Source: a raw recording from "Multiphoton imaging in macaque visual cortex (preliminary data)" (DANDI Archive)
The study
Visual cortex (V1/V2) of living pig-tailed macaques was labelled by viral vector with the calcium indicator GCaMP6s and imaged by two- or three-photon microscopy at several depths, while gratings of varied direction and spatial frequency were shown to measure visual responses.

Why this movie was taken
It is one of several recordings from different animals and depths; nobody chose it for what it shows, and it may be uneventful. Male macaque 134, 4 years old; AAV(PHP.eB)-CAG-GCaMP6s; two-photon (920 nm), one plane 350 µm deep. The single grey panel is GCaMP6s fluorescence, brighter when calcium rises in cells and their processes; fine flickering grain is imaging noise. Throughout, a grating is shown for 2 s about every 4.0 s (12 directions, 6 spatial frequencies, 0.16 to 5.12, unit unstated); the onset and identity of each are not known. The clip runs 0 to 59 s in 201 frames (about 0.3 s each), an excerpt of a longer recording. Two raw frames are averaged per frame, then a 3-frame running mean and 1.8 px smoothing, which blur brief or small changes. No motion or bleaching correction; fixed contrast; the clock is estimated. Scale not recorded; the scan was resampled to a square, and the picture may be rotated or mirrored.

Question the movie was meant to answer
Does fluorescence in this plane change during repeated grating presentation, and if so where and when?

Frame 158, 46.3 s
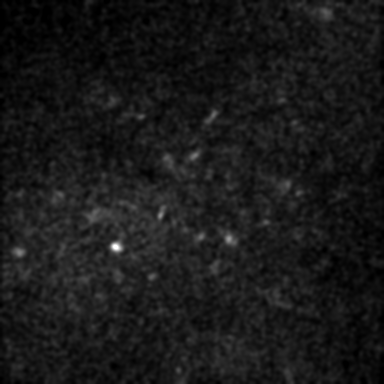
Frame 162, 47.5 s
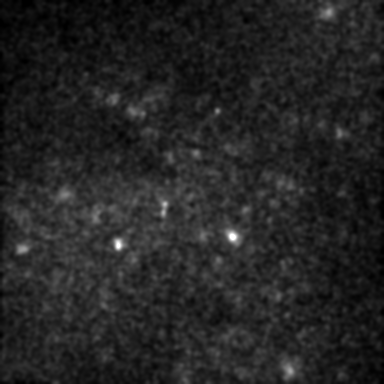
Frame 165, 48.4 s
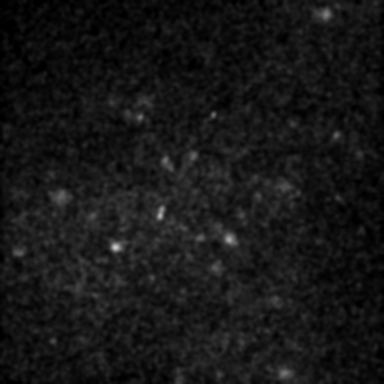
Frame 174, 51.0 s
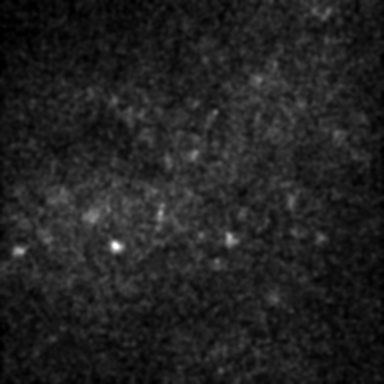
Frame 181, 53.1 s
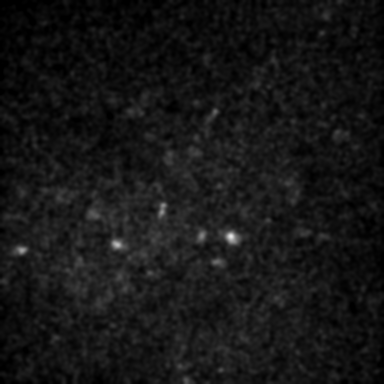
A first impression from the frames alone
Successive broad crests occupy different, partly complementary territories. Seen: at 43.7 s haze is strong through the centre and upper middle but weak along the bottom. At 47.5 s it favours the compact profile's side and lower regions. Around 50.4-51 s it includes the compact profile's side and the upper far part. At 55.5 s it forms a central band reaching the far soma. At 58.4 s it fills the centre and lower far side. Known: macaque cortex clusters neurons by orientation and other preferences. Inference: neuropil footprints may reveal functional domains even where few somata are resolved, with each grating selecting a different set. Unequal labelling and optical vignetting shape every footprint, but fixed factors cannot change it between crests.

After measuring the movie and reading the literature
Brain haze brightens in different, overlapping patches
In monkey visual cortex shown changing gratings, the diffuse glow between cell bodies rose with a different, overlapping pattern in each of the last five waves of activity, as expected if similarly tuned neurons sit together, but whether each grating picked its own patch could not be tested because the stimulus log is missing.

What could not be tested comes first. Whether each grating selects its own cortical territory needs the stimulus log, which cannot be aligned. In this movie footprints do not recur above chance (2 of 78 crest pairs above r 0.6), and the 13 crests are not significantly locked to the 4 s cycle (p about 0.10). The domain reading is therefore an inference.

What is seen is solid. Over the last five crests (43.4 to 58.7 s), the haze between cells rises with five different but overlapping footprints. The lower right takes 0.08 of the field-average rise at 43.4 s and 1.73 at 58.7 s; the top right takes 1.69 at 51.3 s and 0.41 at 58.7 s. Left and centre join all five, so the territories are only partly complementary. Map correlations run from -0.29 to 0.66. A simulated movie with one fixed footprint, real drift, realistic noise and equivalent blurring gives 0.86 to 0.96, so uneven labelling, vignetting and image processing do not explain it. Lateral motion explains no more than chance. Axial proxies do not either, but they are weak.

The haze looks like clustered neural activity. Residual correlation falls from 0.7 between neighbouring tiles to about zero at 132 px, and 46 of 60 cell-like spots follow nearby haze better than distant haze. Out-of-focus cells cannot be separated from neuropil.

Two of five other movies show the same behaviour: the same animal at 400 um (10 of 13 crests internally consistent) and another animal at 350 um (7 of 9). There some footprints return almost unchanged (r>0.8 in 4 of 78 and 3 of 36 pairs), and in the first, opposed footprints alternate. The three deeper three-photon movies do not show it: their within-crest consistency is no greater than away from crests. Weaker signal may be the reason, but that was not shown. Two animals is the whole positive sample.

Functional domains selected by gratings remain the likeliest cause (about 55%); spontaneous modular activity, alone or mixed, is a serious rival (about 25%).

The nearest opened paper is PMC4956408, which maps orientation columns in macaque V1 by wide-field GCaMP. PMC8055908 gives averaged two-photon pixel maps of clustered responses in macaque V1 that cover cells and neuropil. In mouse, which lacks columns, neuropil is coherent over 200 um (PMC5519560). The dataset record reports no results. What remains new is only that unaveraged crests show the pattern here; this is a sound illustration of known organisation, not a discovery.

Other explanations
1) Lateral motion: drift and a 0.49 Hz oscillation of a few px (probably breathing) exist. Shift regressors explain 11.4% of residual variance (time-shifted null mean 10.4%, 95th percentile 13.9%); 2.3% of residual power lies in that band. About 2%.
2) Axial motion: only proxies were possible. Structure similarity to the mean image is 0.59 to 0.65 at the five crests and 0.52 to 0.64 at troughs; similarity plus two landmark brightnesses explain 2.4% of footprint variance, null mean 4.7%. These proxies are insensitive to small tilts, so about 4%.
3) Uneven labelling, vignetting or global gain alone: contradicted by the control (1 simulated movie). About 1%.
4) Spontaneous modular activity rather than grating-selected responses: not excluded. The weak phase locking here and absent recurrence leave it open; the regular last crests favour stimulus drive. About 25%, alone or mixed.
5) Out-of-focus cells instead of neuropil: cannot be separated; still neural, so a change of label (either or both likely).
6) Haemodynamic change: unlikely for a field-mean display value that roughly doubles in 2 s (black level uncertain). About 1%.

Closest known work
Nearest: PMC4956408 (passages opened): wide-field GCaMP6f in awake macaque V1, columnar patterns and orientation maps with pinwheels, reproducible between sessions (r 0.80 in one example). Same: population GCaMP footprints in macaque V1. Differs: wide-field, averaged over 10 repeats, stimulus known.
PMC8055908 (passages opened): two-photon macaque V1, 920 nm, pixel-based dF maps described as suited to comparing cell bodies and neuropil; clustered chromatic responses. Differs: chromatic stimuli, averaged repeats.
PMC7738493 (passages opened): two-photon GCaMP6f, anaesthetised macaque V1, gratings; cell tuning clusters at close distance. Differs: cells, not haze.
PMC5519560 (passages opened): mouse V1 neuropil responds to gratings but is coherent over about 200 um. Differs: no columns.
PMC11109213 (not opened, abstract): modular activity in juvenile ferret cortex; bears on the spontaneous rival.
PMC10213453 (passages opened): nothing on this point in the passages seen.
Left as new: only that unaveraged crests show it in this unpublished recording.

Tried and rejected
Against the reading: recurrence absent in the main movie; phase locking not significant, p about 0.10; no consistent footprints in 3 of 5 other movies; 5 of 13 main crests with within-crest r at or below 0.3, and some consistency (0.19) also away from crests; 15 of 60 spots with negative own-haze correlation; no tile above |z| 5 with inflated noise. Rising half against falling half with separate trough baselines was uninformative (0.23 within, 0.01 between), probably because slow decays enter each trough. A small excess of alike pairs in three-photon 349 (2 of 120 above 0.6, null 0%) is neighbours early in the clip, and was not counted. dF/F at dim borders was discarded. Domain size not estimated: no scale.
Processing: 2-frame averaging, 3-frame running mean and 1.8 px smoothing cannot create differences over more than 100 px between crests 4 s apart, and the simulated movie with equivalent blurring did not. The single plane and the 59 s excerpt of a longer recording limit recurrence tests and hide out-of-plane sources.

